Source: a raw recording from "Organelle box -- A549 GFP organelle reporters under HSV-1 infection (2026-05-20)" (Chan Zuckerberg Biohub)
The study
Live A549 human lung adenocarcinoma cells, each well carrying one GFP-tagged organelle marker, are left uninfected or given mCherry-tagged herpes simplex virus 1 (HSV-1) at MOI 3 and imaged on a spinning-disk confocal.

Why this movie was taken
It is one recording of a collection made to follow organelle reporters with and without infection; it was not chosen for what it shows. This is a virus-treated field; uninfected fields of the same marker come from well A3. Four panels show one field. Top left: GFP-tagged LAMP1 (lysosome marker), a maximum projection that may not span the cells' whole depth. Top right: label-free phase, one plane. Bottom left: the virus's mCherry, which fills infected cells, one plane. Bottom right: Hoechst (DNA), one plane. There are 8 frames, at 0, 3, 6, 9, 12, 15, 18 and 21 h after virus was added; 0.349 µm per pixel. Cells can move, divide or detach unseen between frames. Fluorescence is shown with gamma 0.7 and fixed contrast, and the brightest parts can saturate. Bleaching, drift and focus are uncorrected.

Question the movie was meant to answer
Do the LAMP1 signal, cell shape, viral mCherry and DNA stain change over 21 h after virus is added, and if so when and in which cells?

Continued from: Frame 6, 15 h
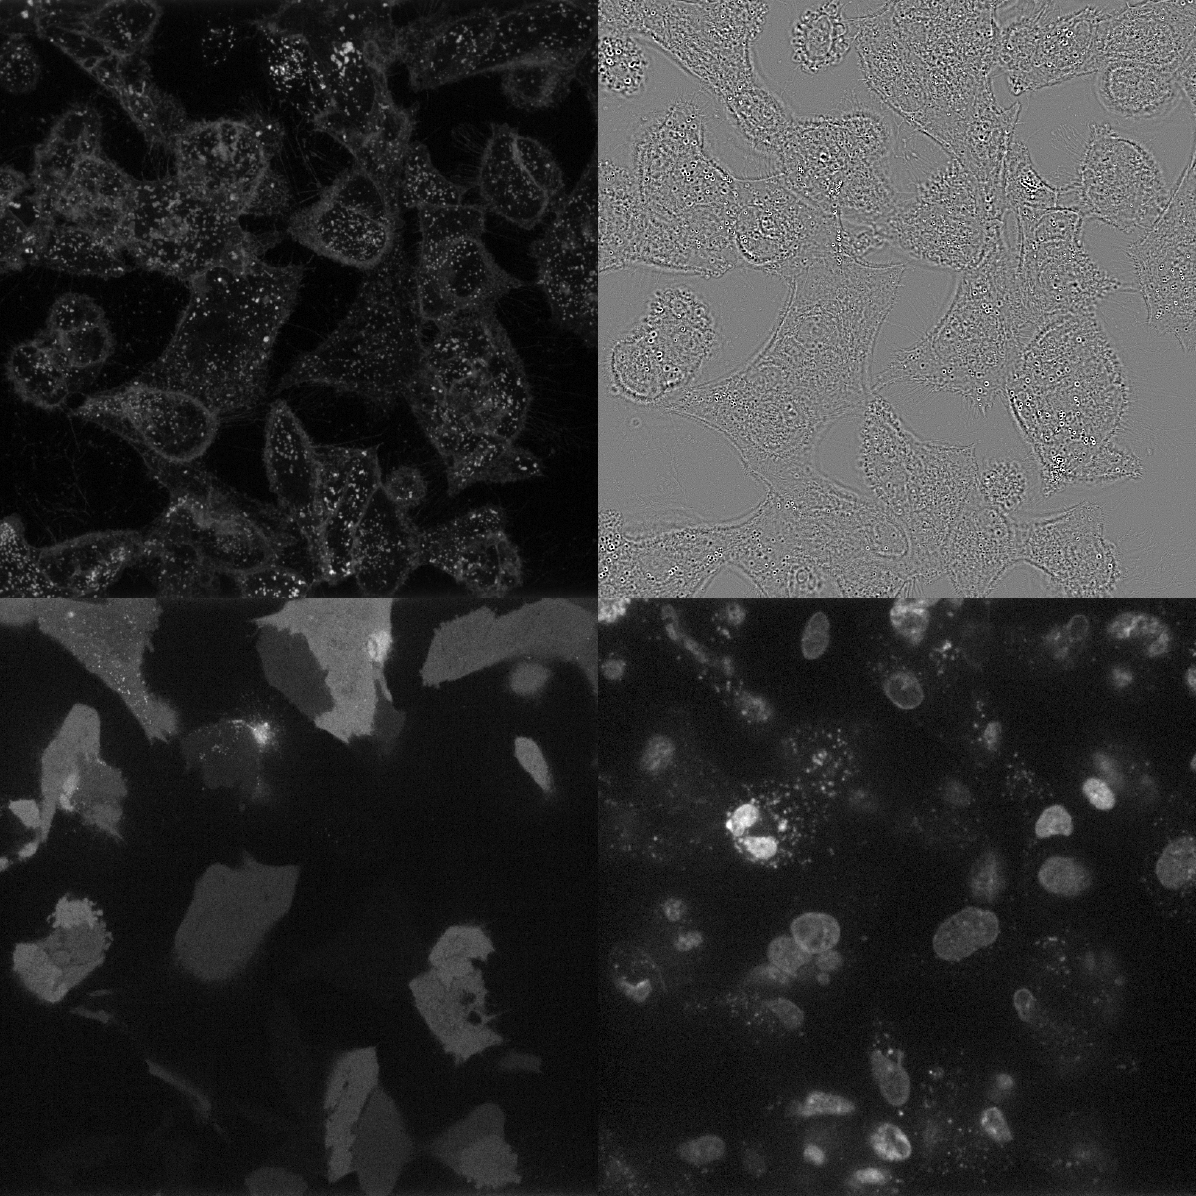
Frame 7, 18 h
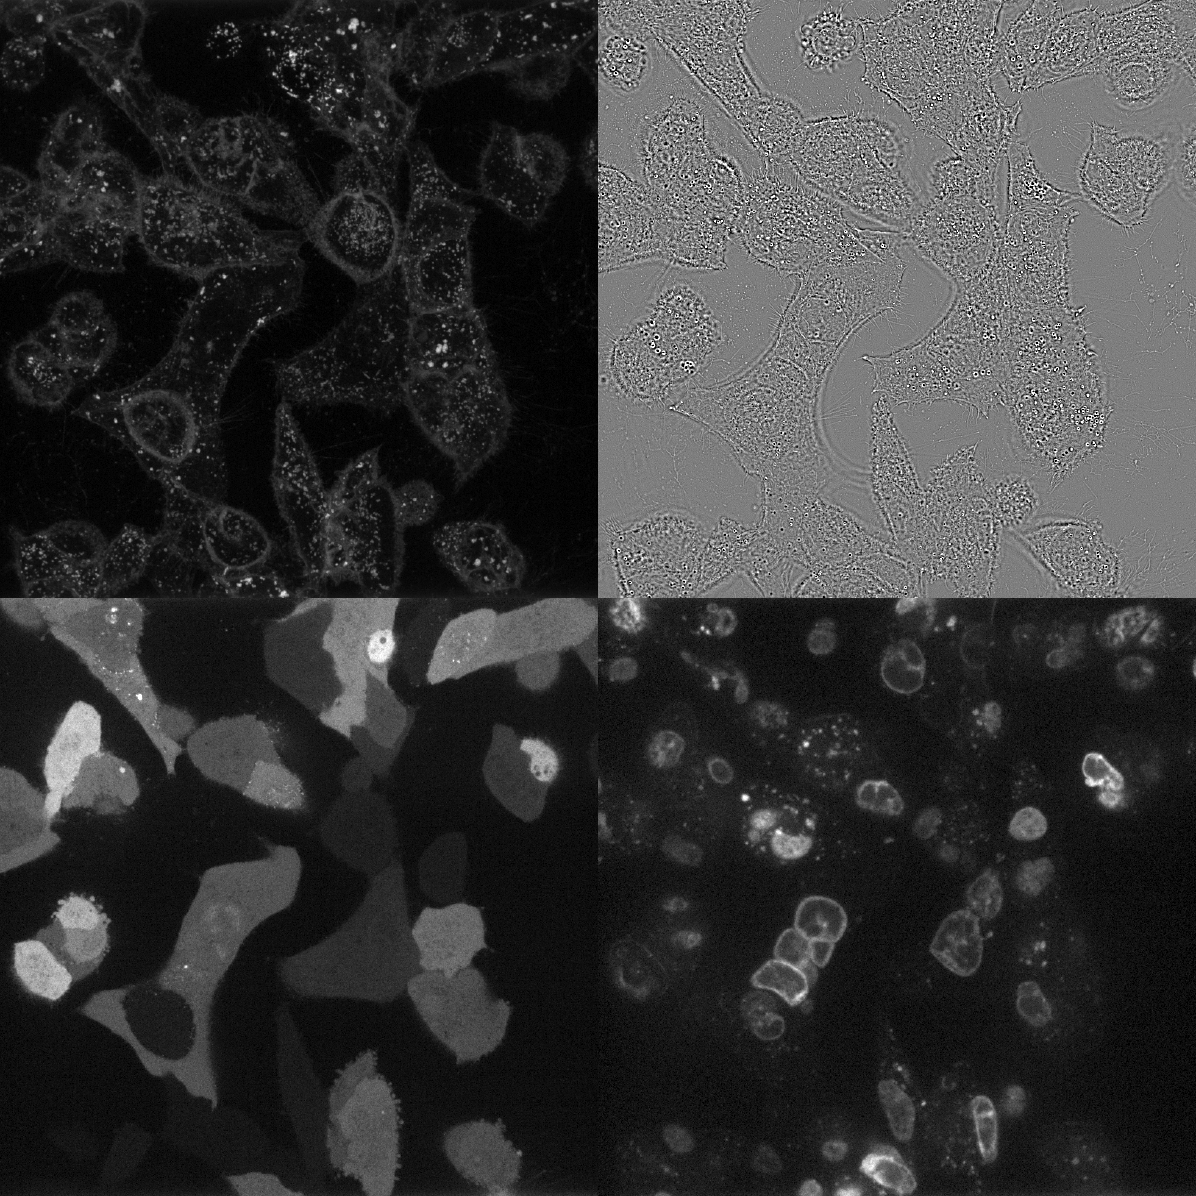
Infection now involves most of the layer. Early positive cells hold more mCherry, and much of the formerly dark central group is faintly positive. The focal plane seems to cut higher through the cells, enlarging some profiles: the former crescent cell is full again, supporting a lifted body. Beside the small bright cell on the right, a larger neighbour has newly switched on; it carries the bright multilobed nucleus present since the start, so that nucleus did not mean a dying cell.

Host chromatin is strongly displaced. Several mCherry-positive cells, including that neighbour, have bright nuclear rims around dark interiors, fitting enlarged replication compartments; in other work such compartments press host chromatin to the nuclear edge [PMC6832731]. The broad cell contains several abutting rimmed nuclei or lobes, but a cluster of bright lobes lay in the same place before its mCherry appeared, so a multinucleate or lobed cell fits better than recent viral fusion. Its mCherry now extends around a rounded, LAMP1-outlined, nearly dark neighbour.

mCherry puncta are larger in the formerly tailed cell and appear in others. One mCherry-dark cell at the right edge has gone, by detachment or migration, leaving fibres and debris.

Lysosomes survive as puncta but are coarsening: fewer are present, and large ones make up about a fifth of them, roughly twice the share at 0 h. Overlap of puncta in thicker cells may add to this. The broad cell shows particularly few.

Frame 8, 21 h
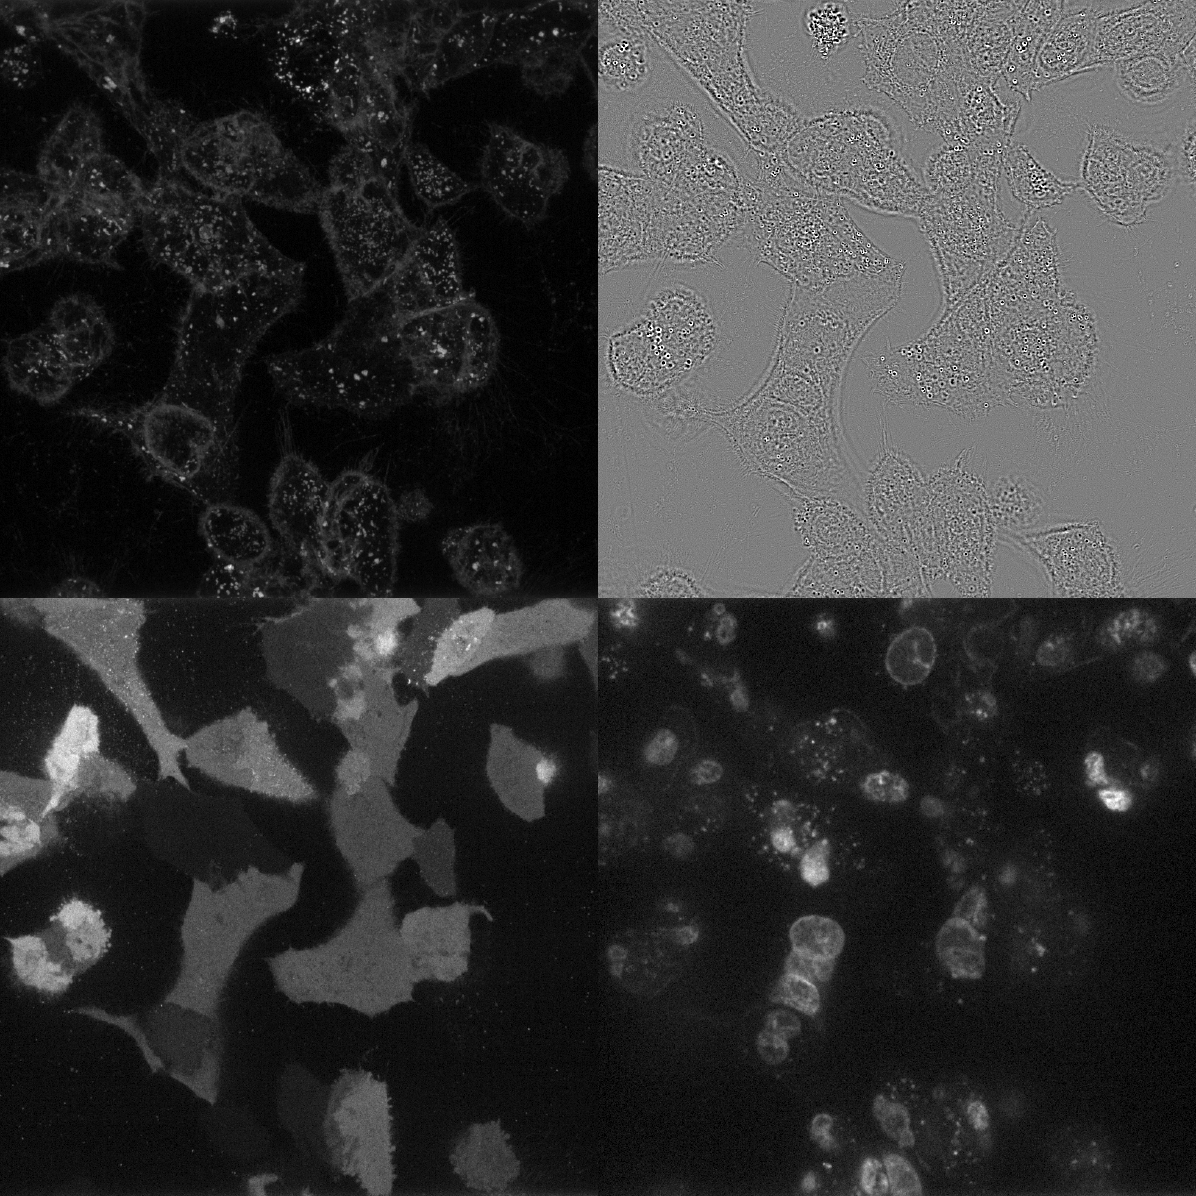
Viral expression is reaching the last dark cells while the layer keeps shrinking; gaps now cover over two fifths of the field. The central group has gained mCherry, and the cell with bright lumped nuclear material and Hoechst granules is now faintly positive, so it has been able to make viral protein. The rounded cell beside the broad one has also switched on, but a sharp reporter step still separates them, arguing against their fusion. Some central neighbours now have more similar mCherry levels, from either fusion or delayed expression.

At the right of that group, cells have pulled inward, leaving LAMP1-marked fibres; lower-left cells have detached or migrated away. The mCherry-dark cell that had been blebbing since 12 h around a smooth nucleus has now shrunk, condensed its nucleus and become highly refractile, so it is probably dying without having shown detectable reporter. Small mCherry specks dot the cell-free surface, probably fragments left by retracting or lost cells; clumped virus is possible too.

A lower focal plane probably explains the ragged mCherry edges, softer nuclear rims and loss of large mCherry puncta, and may be why the specks are seen only now. Lysosomes remain discrete, so infection has not collapsed them by 21 h. They are not unchanged, however: there are fewer, and about a fifth are now large, with the broad cell sparse and some central cells holding the biggest.

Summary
HSV-1 uses each A549 nucleus to express and copy its genome, and mCherry reports when that programme has made enough protein to see. At 0–3 h the layer was nearly confluent, mCherry-dark and filled with dispersed LAMP1-marked lysosomes. At 6 h one edge cell was faintly positive and the layer began to loosen. By 9 h roughly ten cells expressed mCherry, and gaps crossed by LAMP1-marked fibres showed that cells were retracting while still anchored.

From 12 h mCherry deepened in early cells and appeared in others, although the first positive cell was lost from view; by 21 h nearly all remaining cells were positive at very different levels. This stagger probably reflects differing genome numbers, replication rates and perhaps secondary spread. Some nuclei developed chromatin rims around dark interiors, most clearly at 18 h, fitting viral replication compartments that displace host DNA. Gaps grew from about 10% of the field at 9 h to over 40% at 21 h. Lysosomes never collapsed, but they became fewer and coarser.

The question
Largely yes. mCherry is absent at 0–3 h, faint in one cell at 6 h, definite in about ten at 9 h and present in nearly all by 21 h. Shape changes clearly, with first gaps at 6 h, broad retraction at 9–12 h, and rounding in positive and dark cells. Chromatin changes are credible in selected nuclei from 12 h, but single-plane focus prevents a count. LAMP1 stays punctate; cell borders become more prominent, and large puncta (over 2.5 µm², cut scaled to each frame's brightness) rise from about 9% to 21% of the total. Two other infected fields from this well show the same gaps, reporter onset and coarsening. Two uninfected A3 fields show no mCherry rise, close their gaps and have large puncta becoming rarer. Those fields started sparser and come from one well, so infection is the likely but not proven cause. Nuclear Hoechst brightness falls in uninfected fields too, so dimming alone is not viral. Bleaching and thickness prevent judging total LAMP1.

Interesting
1. Cells retracted before most showed mCherry (6–12 h). Early viral proteins or signals from infected neighbours could weaken adhesion; reporter delay could also explain it. The uninfected fields did not retract, so ordinary crawling is unlikely. In other work, HSV-1 lacking pUL7–pUL51 loses focal adhesions and rounds sooner [PMC5215335], so adhesion in infected cells depends on viral as well as host proteins. Stain for ICP4 and focal adhesions at 4–9 h, with UV-inactivated virus and mock controls.

2. Lysosomes became fewer and larger as infection advanced, the reverse of the uninfected trend. Fusion, blocked turnover, or overlap of puncta in rounded cells could do this. Moderate confidence in the change, low in its cause. Image LAMP1 in three dimensions with an acidity probe.

3. The broad cell's abutting nuclei probably predate its mCherry: a cluster of bright lobes lies there from the first hours, and is present at 12 h when the cell is almost dark. This favours a multinucleate or lobed cell over late viral fusion. Moderate confidence, as identity across 3 h gaps is unsure. Mix two differently labelled populations to detect fusion.

4. mCherry puncta are clear in some positive cells from 12 h, notably the tailed one. They could be reporter aggregates or acid-resistant mCherry in lysosomes. They overlapped LAMP1 slightly more than chance at 18 h and not at 21 h, which settles nothing because the optical depths differ. Test matched-plane colocalisation and bafilomycin.

